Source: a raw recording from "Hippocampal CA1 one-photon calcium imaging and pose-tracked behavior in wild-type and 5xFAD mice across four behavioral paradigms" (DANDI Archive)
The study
A collection of 201 sessions from 47 mice, made for asking how CA1 cells represent place, movement, objects and context across days, genotypes and treatments (saline or the NMDA-receptor blocker MK-801).

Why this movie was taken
It is one of many, not chosen for its content. Mouse F12, a 12-month-old male 5xFAD (amyloid model of Alzheimer's disease), freely explores a round 98 cm open field on day 3 of 3, one day after MK-801 (0.3 mg/kg); no injection today. Dorsal CA1 is seen through a GRIN lens with a head-mounted miniscope; GCaMP6s brightens as calcium rises in active neurons. Left: fluorescence. Right: local dF/F rise above each pixel's 30th percentile, diffuse background removed (black 0, white +74.9%), so field-wide changes show only on the left. 178 frames, 0 to 59.43 s, about 0.34 s apart, each averaging 10 raw frames; brief events are blurred. Pixels 2.47 µm. The clip starts 167 s into the session. Video was motion-corrected by the authors and lossily compressed (blocky texture); no bleaching correction. Tracked speed: 0-1 cm/s until about 18 s, then mostly 2-22 cm/s; rearing 45.8-46.8 s; near the wall except 27.3-28.1 and 35.7-37.7 s (middle zone).

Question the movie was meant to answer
Which CA1 cells show calcium rises, when and where in the field, and do these relate to the animal's movement or position?

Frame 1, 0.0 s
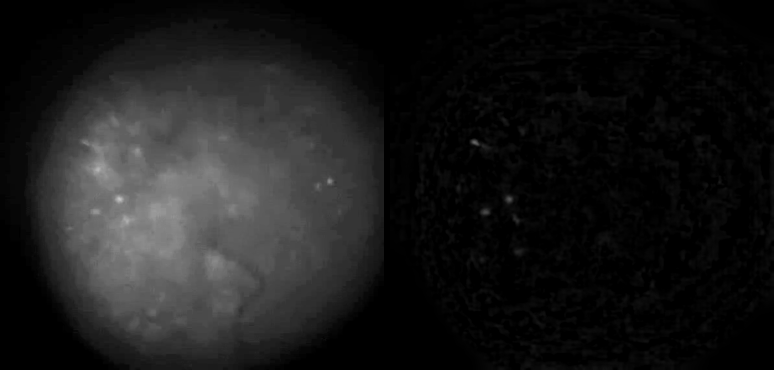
Dorsal CA1 lies beneath the lens, its pyramidal cells packed into a thin layer among interneurons and blood vessels, one probably forming the dark, curved line through the tissue. CA3 and entorhinal inputs excite these cells, local inhibition keeps firing sparse, and spikes, especially bursts, open voltage-gated calcium channels. GCaMP6s binds the calcium and brightens, decaying over about a second or more, so it outlasts the spikes. In healthy rodents, many pyramidal cells fire at particular places during running; at rest, subsets fire together in sharp-wave ripples. Amyloid in 5xFAD mice can disturb excitability and spatial coding. MK-801, given yesterday, should be largely cleared, though lasting effects are possible. The recording asks which cells become active as this mouse rests, then explores.

The mouse is now almost still near the wall, and activity is sparse: a few soma-sized spots and one short streak, perhaps a process or obliquely viewed cell, stand above their own baselines, clustered on one side. Two bright cells on the opposite side show no matching dF/F rise, so they are probably steadily bright, through high resting calcium or strong expression. The broad haze is mostly out-of-focus fluorescence, including neuropil. One frame cannot show whether the active cells are rising or decaying.

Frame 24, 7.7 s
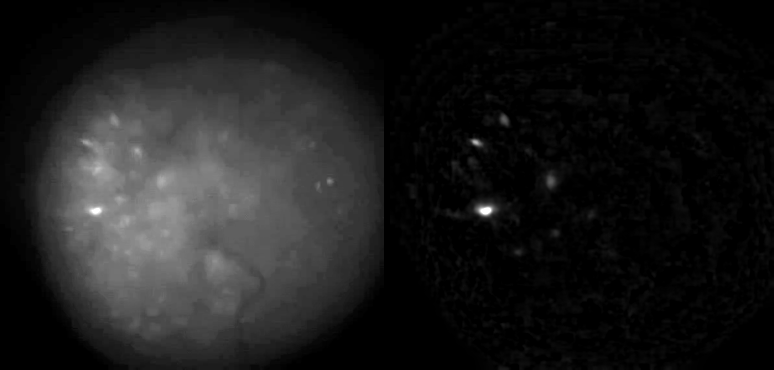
CA1 is active while the mouse stays nearly still, with different cells taking turns rather than rising together. A soma and the streak-like structure flare early; the soma then fades over several seconds, as expected when firing stops and GCaMP6s slowly releases calcium. The streak dims and brightens again, so it is probably the same cell firing in separate bouts. Another soma jumps at 6.0 s together with faint, branching processes, probably its dendrites, which dim within a second while the soma fades more slowly. The strongest response now comes from a cell that had a weaker bout near 2.0 s; its rise from near baseline to the display's ceiling within about 0.7 s suggests a burst or several in quick succession.

With the body hardly moving, crossing place fields cannot explain this turnover. Rest-related firing, including ripples, is plausible, but without field potentials it is a guess, and so is amyloid-driven hyperactivity. The two steady cells still show no clear rise, supporting the earlier reading. Activity remains mostly on one side, perhaps reflecting expression or focus.

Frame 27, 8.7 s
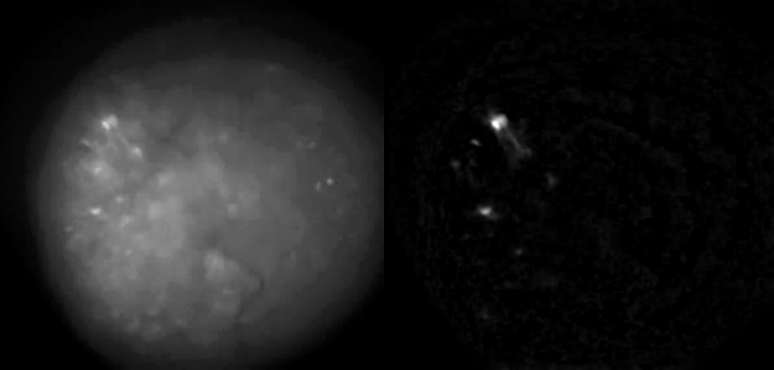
A new CA1 event begins between 8.1 and 8.4 s, when calcium rises in a cell body and in faint, diverging processes that run roughly 100 µm from it. Soma and processes light up within the same averaged frame and remain bright at 8.7 s, so any spread between them is too fast to see here. The processes are probably dendrites, where a burst of back-propagating spikes, perhaps with a dendritic plateau, would open calcium channels. The bright end has two lobes: the rounder one overlaps a soma that was already weakly active, and the brightest point lies just beside it. Two neighbouring cells may therefore contribute.

Apical dendrites normally run away from the lens, so seeing them sideways would suggest that the layer is tilted or curved here, which fits the obliquely viewed streak.

Meanwhile, the strongest cell at 7.7 s fades steadily over the next second, and the streak dims too, consistent with reduced firing and calcium clearance. Activity is still turning over between cells without locomotion.

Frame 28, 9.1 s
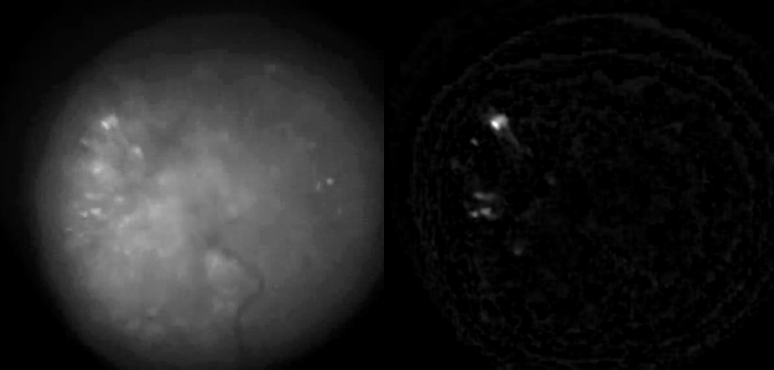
Two more CA1 structures become active, close beside a cell that was already active at 8.7 s. A short bar, about 50 µm long, and a small spot both rise above baseline within one averaged frame, by roughly 20-30% at their peaks, while the older cell dims by about a third. Each is separated from it by roughly 30-45 µm, so they are probably neighbouring cells or pieces of process rather than spread from one soma. Near-simultaneous onset suggests shared excitation or, at rest, recruitment into a ripple-like population burst, but this sampling cannot test that.

The cell that flared with its dendrites now shows weaker processes while its bright end persists. Thin dendrites clear calcium faster than a soma because of their larger surface-to-volume ratio, which fits, although a brighter surround could also hide them.

The diffuse fluorescence of the tissue jumps by about 10% in this one averaged frame, with hardly any change in the number of active cells. This could be a broad rise in out-of-focus neuropil calcium, but a small focus shift or blood-volume change is also possible.

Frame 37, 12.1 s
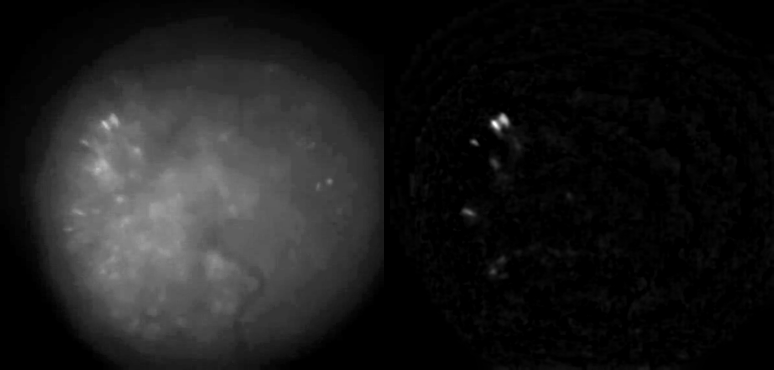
CA1 now shows that the flare with dendrites involves two neighbouring cells, because the two lobes, about 23 µm apart, change independently. One jumps back to the ceiling at 10.1 s and stays high, while the other fades almost to baseline and then rises steeply between 11.8 and 12.1 s. Calcium diffusing within one soma would not do this. The first cell has probably fired again, since it rebrightens and outlasts a single GCaMP6s decay; the second has probably fired a new burst. The processes, lost at 9.7 s, also light again at 10.1 s with the first cell while the second is dimming, so at least some of them probably belong to the first.

Elsewhere activity keeps turning over. The trio active at 9.1 s persists at 9.4 s but has largely vanished by 10.1 s, when a chain of somata and diffuse patches appears farther along the same side, itself weak by 11.1 s. Such rapid, shared loss is quick for GCaMP6s, so a small focus shift may contribute; otherwise these were small, brief calcium rises. One cell near the field's edge lights at 9.7 s, and another about 20 µm from it at 12.1 s. With the mouse still resting, changing position cannot explain this turnover.

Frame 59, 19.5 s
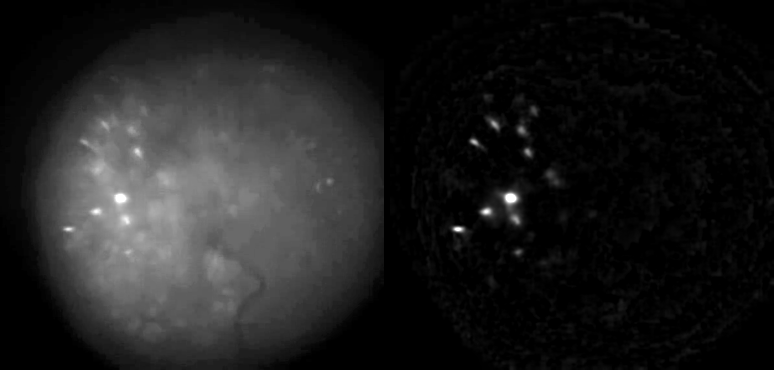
CA1 activity becomes broader as the mouse sets off. Between 18.1 and 19.5 s, about ten structures become active together, including one very bright soma that is near baseline at 19.1 s and at the display's ceiling one frame later. At least three of its neighbours had already been active at rest, one of them just as strongly at 7.7 s, so the same cells take part in both states. The diffuse fluorescence of the whole field also begins to climb at 18.8 s and is up by several per cent, which may be neuropil calcium, though optics or blood volume could contribute. Movement onset could recruit cells through theta-related excitation and arousal, or the mouse may have entered their fields, but one coincidence cannot decide.

Before this, the neighbouring pair decayed to near baseline by 15.1 s. Another soma then reached the ceiling at 15.8 s with a process over 100 µm long, and faded over several seconds. At 16.1 s one of the pair flared again, far more strongly than the other, supporting two separate cells; a process running about 100 µm from it to the other soma lit in that same frame, so it probably belongs to the pair cell. The streak's thin process at 18.1 s runs roughly parallel, strengthening the idea of dendrites seen sideways in a tilted layer.

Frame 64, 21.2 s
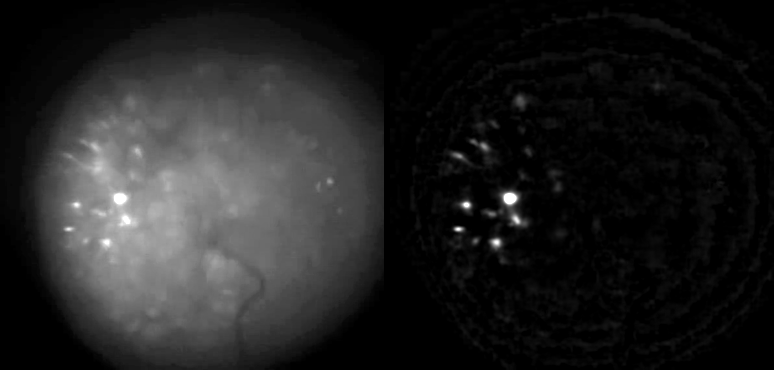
CA1 is changing its active membership as the mouse moves, rather than holding the same cells on together. The brightest soma rises further from 19.5 to about 20.1 s and stays near the display's ceiling, so it is probably still firing or has fired a large burst that GCaMP6s reports slowly. Faint extensions beside it are clearest at 19.8-20.1 s; they may be proximal dendrites, but light scattered from so bright a soma could look similar.

The cells farther along the same side fade gradually from 19.8 s, as expected when firing falls and calcium clears. Others take over: one soma appears at 20.1 s and is brighter by 21.2 s, an elongated structure with a faint process emerges, and another soma is weak at 20.8 s then jumps at 21.2 s.

These staggered onsets weaken the idea of one movement-onset pulse driving every cell. The diffuse fluorescence does climb smoothly with the mouse's speed, to about 15% above its resting level, so a graded, movement-linked rise in out-of-focus calcium may accompany the cell-by-cell changes; focus or blood volume could add to it. Successive place fields could explain the order, but repeated visits would be needed to show it.

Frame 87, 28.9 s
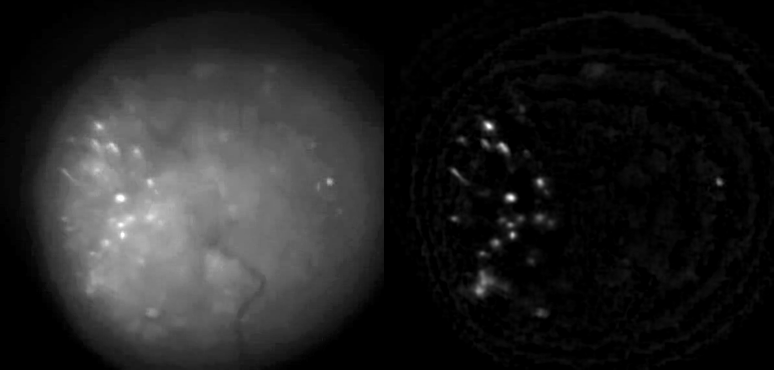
CA1 keeps rotating its active cells as the mouse runs, and one cell fires a large event. This cell is bright by 21.8 s and stronger at 23.5 s, when calcium also fills a process more than 100 µm long, probably a dendrite. The process fades first, while the soma stays bright until 26.2 s and is weak by 28.9 s, when a close neighbour is active instead.

The earlier brightest soma decays from 22.8 to 26.5 s, then jumps again at 26.9 s and peaks at 27.2 s, together with a neighbour and just before the mouse's brief crossing of the middle zone. At least four more cells jump at 27.5-27.9 s, during the crossing. Both bouts of the brightest soma therefore begin near the wall, so a place field there is possible; speed, direction or multiple fields could also contribute, and two bouts cannot separate these.

One of the two opposite cells I called steady rises from about 21.5 s, roughly 3 s after movement began, doubles its local signal by 23.5 s and then partly falls. The other stays flat, so a focus shift is unlikely and this cell is not simply constant. Blurred central events at 22.5 and 23.8 s suggest active cells out of focus there.

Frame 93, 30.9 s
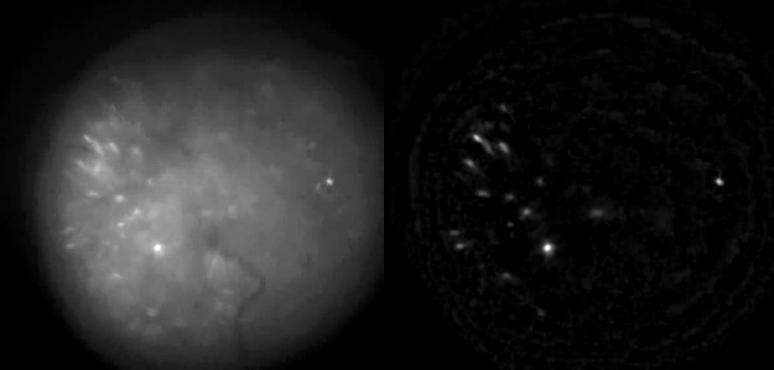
CA1 hands activity to new cells as the running mouse comes almost to a stop, its mean speed falling from 18 cm/s in the two seconds before 30 s to 2 cm/s after. A soma near baseline at 29.9 s is the brightest in the field at 30.2 s, peaks near 30.6 s and starts to dim, suggesting a burst, perhaps on entering a place field or on stopping. The cell that restarted near the middle zone decays meanwhile, as expected once its firing falls.

Before this, a structure about 90 µm long flares at 29.5 s; its halo vanishes within a frame or two, leaving a slower-fading streak, probably a soma with dendrite. Broad blurred bands elsewhere also fade by 30.2 s, perhaps out-of-focus processes, though a small focus shift could contribute. The diffuse fluorescence starts to fall as the mouse slows.

One formerly "steady" opposite cell now rises clearly, to more than twice its resting signal, while its neighbour does not, confirming that it is active.

Several short streaks near the field's edge now point roughly toward its centre. Lens aberration can stretch somata this way, weakening my tilted-layer reading for short streaks, less so for the long processes.

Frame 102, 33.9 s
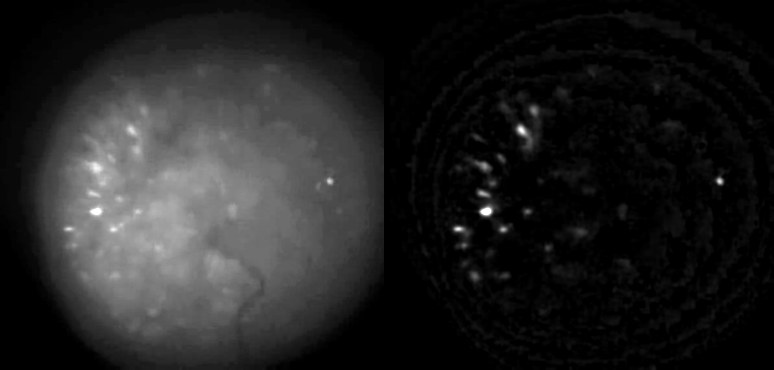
CA1 passes activity through another set of cells, first while the mouse pauses near the wall and then as it runs again. The soma that led at 30.9 s fades over about 3 s, as expected if firing falls and GCaMP6s slowly releases calcium. A cell about 100 µm away brightens by 31.6 s, followed by an elongated cell at 31.9-32.2 s that outlasts it. Another soma then jumps from near baseline at 32.9 s to near the display's ceiling one frame later, suggesting an intense burst; it is the cell that was strongest at 7.7 s, at rest. Handover during the pause fits sequential place fields poorly, while the later jump could reflect place, speed or heading.

By 33.9 s, calcium has risen in a bright body with a paler, forked extension about 100 µm long, probably dendrites or two overlapping cells. Two cells 60-80 µm from the brightest soma follow it by about 0.7 s, so a single shared pulse is unlikely.

The diffuse fluorescence falls during the pause and recovers from 32.6 s as running resumes. The opposite cell dims by 31.9-32.2 s and recovers by 32.9 s in parallel, while its steady neighbour holds, so its dip is probably a real fall in calcium rather than focus.

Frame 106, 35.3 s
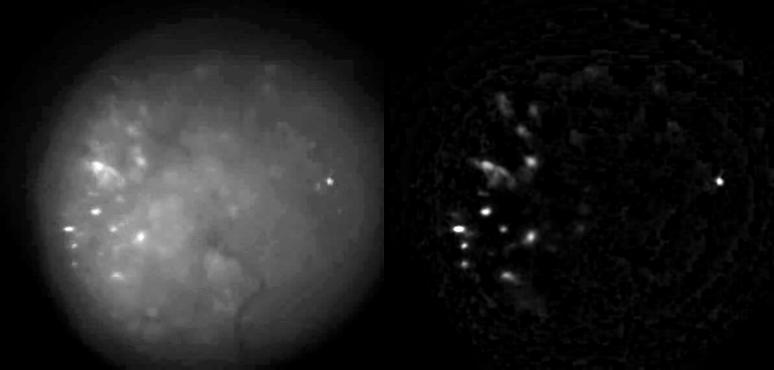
CA1 recruits a cluster of neighbouring cells, then starts a second group as the mouse nears its second middle-zone crossing. Near the field's edge, one cell, also bright at 19.5 s, reaches the display's ceiling by 34.2 s, and two somata beside it, about 45 µm apart, rise by 34.2-34.6 s. All three remain active at 35.3 s, although the two somata are already fading. Shared input or overlapping fields could explain this, but one pass cannot show it.

The earlier brightest soma fades slowly, as GCaMP6s should after a burst. Of the two cells that followed it at 33.9 s, one fades from 34.2 s while the other is the edge cell that persists, so they are separate cells. The forked body at 33.9 s also dims, its extension first.

At 34.9 s calcium fills a second process beside an active streak, and by 35.3 s a branched structure about 140 µm long is lit, probably dendrites of one or more cells. Two somata also jump then. The central haze and vessel outline change together, suggesting some focus shift, yet older cells decay smoothly, so these jumps are probably real.

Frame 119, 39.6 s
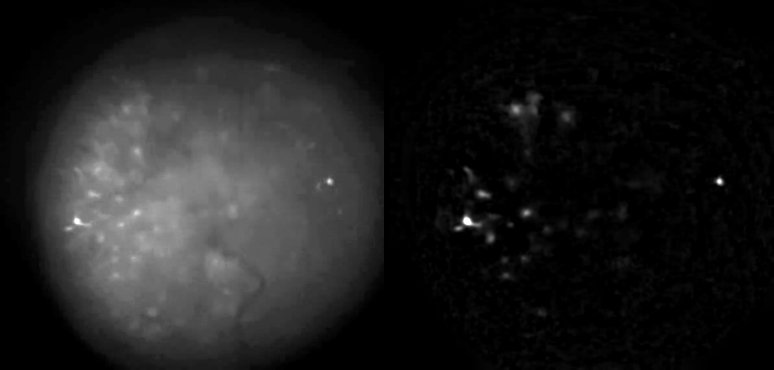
CA1 replaces most of its active set as the mouse crosses the middle zone and returns toward the wall. The branched structure and the two somata beside the bright edge cell fade from 35.3 s, while the edge cell stays bright until 36.6 s, so firing in that cluster does not end together. During the crossing, a large soma surges by 36.3 s and a more central one appears by 36.6 s. The central one decays over about 2 s; the large one stays near the ceiling until 37.6 s before falling, so it probably fired longer.

By 37.6 s another soma, about 30 µm from the dimming edge cell, flares with a short process, probably a proximal dendrite. It remains very bright at 39.6 s, near the wall, suggesting continued firing or a large burst. Smaller cells join at 38.3-39.6 s. Place fields, heading or speed could drive these handovers.

The opposite cell climbs further as other cells turn over, to about three times its resting signal, while the diffuse fluorescence declines with the mouse's slowing, favouring real prolonged activity over focus alone.

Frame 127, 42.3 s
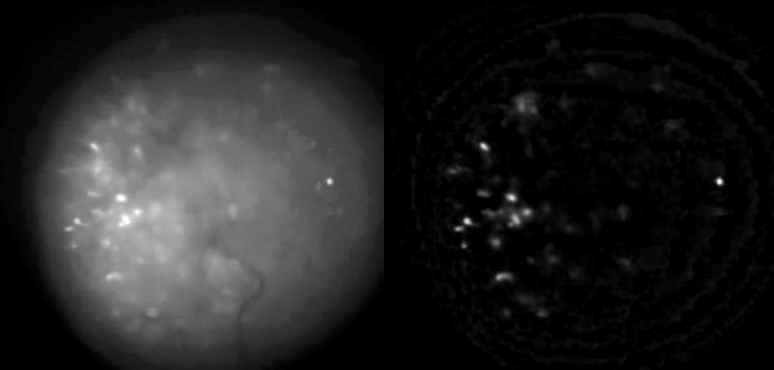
CA1 recruits new cells one after another near the wall, then several neighbours together as the mouse breaks into its fastest run. The edge soma and its process dim from 40.3 s as GCaMP6s releases calcium. By 40.6 s another soma flares with a diffuse extension, about 80 µm overall. The extension is nearly gone by 42.0 s while the soma stays bright, as expected if it is a thin dendrite clearing calcium faster, though an out-of-focus neighbour could also fade. Of two small cells newly active beside the edge soma, one peaks at 41.3 s while the other is already fading, so they fire separately.

A curved structure lights by 42.0 s. At 42.3 s, at least two somata jump within one averaged frame beside a decaying cell that rebrightens slightly, all within about 70 µm. They are the soma that dominated at 19.5 s and a neighbour that was active with it then, so a pair recruited as the mouse set off returns together. Shared input or overlapping place fields could do this; scattered light may exaggerate the overlap. The diffuse fluorescence also starts to climb again. A focus shift alone fits poorly, because the edge cells barely change then. The opposite cell stays elevated.

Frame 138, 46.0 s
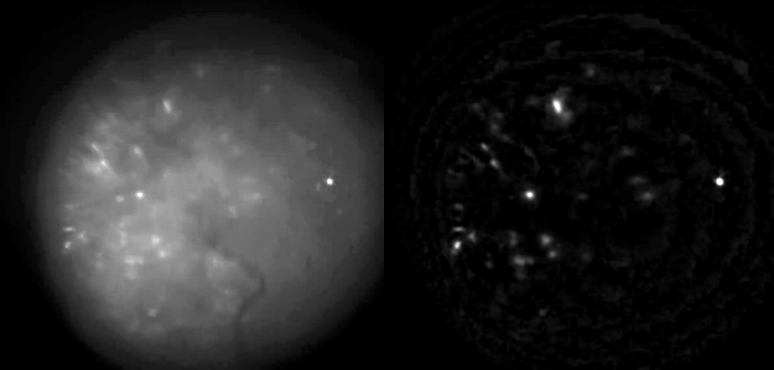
CA1 completes the group recruitment that began at 42.3 s and then hands activity to other cells as the mouse begins to rear. By 43.0 s the cluster is near its peak, and at least two somata closer to the field's edge have jumped, followed by smaller cells at 43.3 s. Much of this group is the one that lit as movement began: 11 of the 18 structures active at 19-24 s are active again at 42-46 s, about twice the chance expectation and in broadly the same order, but over a shorter time now that the mouse runs faster. A repeated pass through the same place fields would do this; so could a shared sequence tied to running. The diffuse fluorescence peaks about 25% above rest.

The members separate as they fade. By 44.3 s two short structures, each about 45 µm, light end to end; one lies on the soma that flared at 15.8 s, so they are probably two cells rather than one process.

A soma silent at 44.3 s reaches the display's ceiling by 45.0 s, before tracked rearing starts at 45.8 s, so the raised posture cannot have triggered it; preparation to rear, or position, could have. By 46.0 s an elongated body is bright about 35 µm from a blurred patch lit earlier, probably a second cell. The opposite cell remains strongly elevated.

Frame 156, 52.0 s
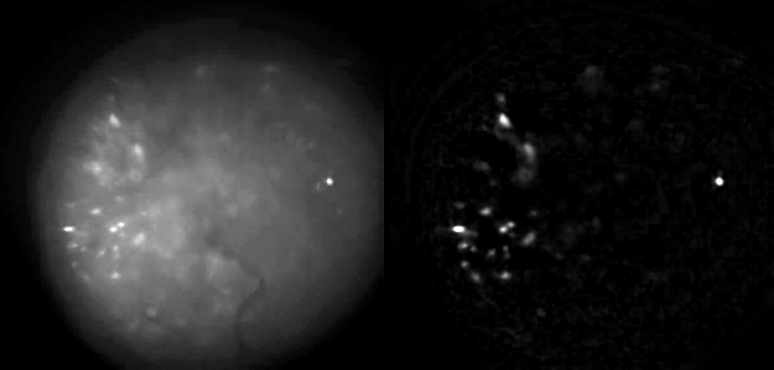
CA1 recruits a separate group of cells during the rear, then replaces it as the mouse resumes moving near the wall. At least three somata, two of them about 35 µm apart, jump at 46.0-46.7 s, while the body is raised, and a thin streak about 100 µm long, probably a dendrite, lights at 46.7 s; all have largely faded by 49.0 s. The elongated body dims by 47.0 s, while the compact soma that peaked before the rear brightens again at 47.0 s, just after it ends. Activity tied to rearing is possible, but one rear cannot separate posture from place.

By 47.7 s another soma jumps to the display's ceiling and decays over about 3 s, as GCaMP6s should after a burst. A cell near the field's edge outlasts it, and a neighbouring pair stays bright from 49.0 to 51.0 s. About ten small cells are active by 51.0-52.0 s, and an edge soma silent at 50.4 s is near the ceiling by 51.7 s. Most of these also took part in the edge group at 33-36 s: 12 of 17, about five expected by chance, so an ensemble has probably returned.

Focus may contribute to the change from streaks to spots, but the staggered rises and smooth decays favour real turnover. The opposite cell remains elevated.

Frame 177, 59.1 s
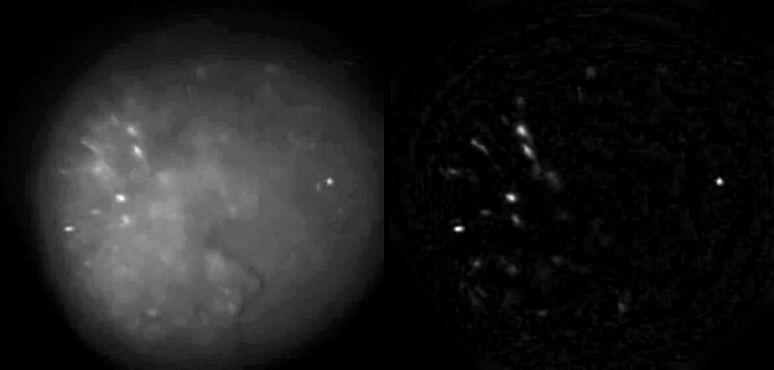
CA1 ends the clip with another handover as the mouse moves slowly near the wall. Most of the small cells active together at 52.0 s fade by 54.4-55.7 s, whereas the edge soma stays bright and strengthens again by 55.7 s. Outlasting a single GCaMP6s decay, it has probably fired repeatedly.

An elongated soma with a short process, probably a proximal dendrite, jumps by 54.1 s, just before a neighbouring bright cell begins a roughly 3 s decay. A soma weakly active at 52.0 s had gone quiet, then reaches the ceiling at 55.1 s, a separate bout. Two neighbours within about 100 µm follow at 56.4 s. These three were also active together at 19.5 s, and the latter pair also jumped together at 42.3 s, so they return as a unit. The first then fades, while the pair dims, brightens again at 58.4 s and fades. Repeated entry into shared place fields would explain this, but so could common input.

By 58.4 s a new soma lights beside the elongated cell, and a thin process about 55 µm long, with a fainter tail, brightens by 59.1 s. From 57.8 s the opposite cell loses about a fifth of its local signal as the mouse slows and the diffuse fluorescence falls, so its activity may be subsiding.

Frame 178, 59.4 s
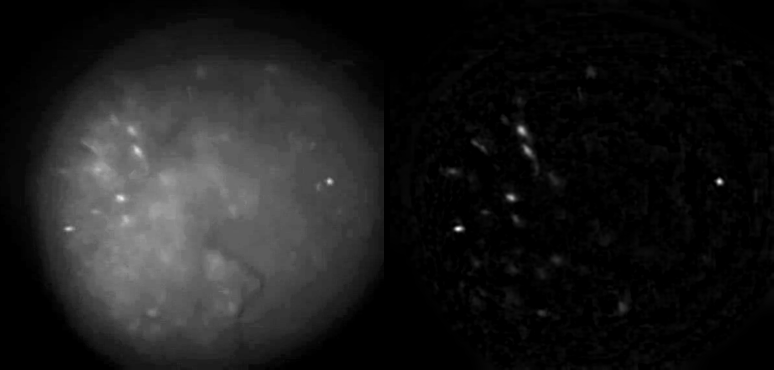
CA1 ends the clip in a mostly fading phase, with no clear new event in this last 0.3 s. The two neighbouring somata that lit near the end, and several smaller cells, dim together, consistent with less firing and calcium clearance. The elongated soma keeps its curved process, supporting a proximal dendrite, while the separate thin process loses its faint far end. The edge soma and the opposite cell are still well above baseline but have been falling for a second or two, so their firing has probably dropped too. The diffuse fluorescence is back near its resting level as the mouse slows.

Over the minute, CA1 passes activity among small, changing sets of cells, about two or three at a time at rest and about eight while exploring, and some sets return. Turnover before locomotion shows that changing place alone cannot explain it. The diffuse signal follows running speed closely, but during running, place, speed and heading remain tangled for single cells, and one 5xFAD mouse without a comparison cannot show an effect of amyloid or MK-801.

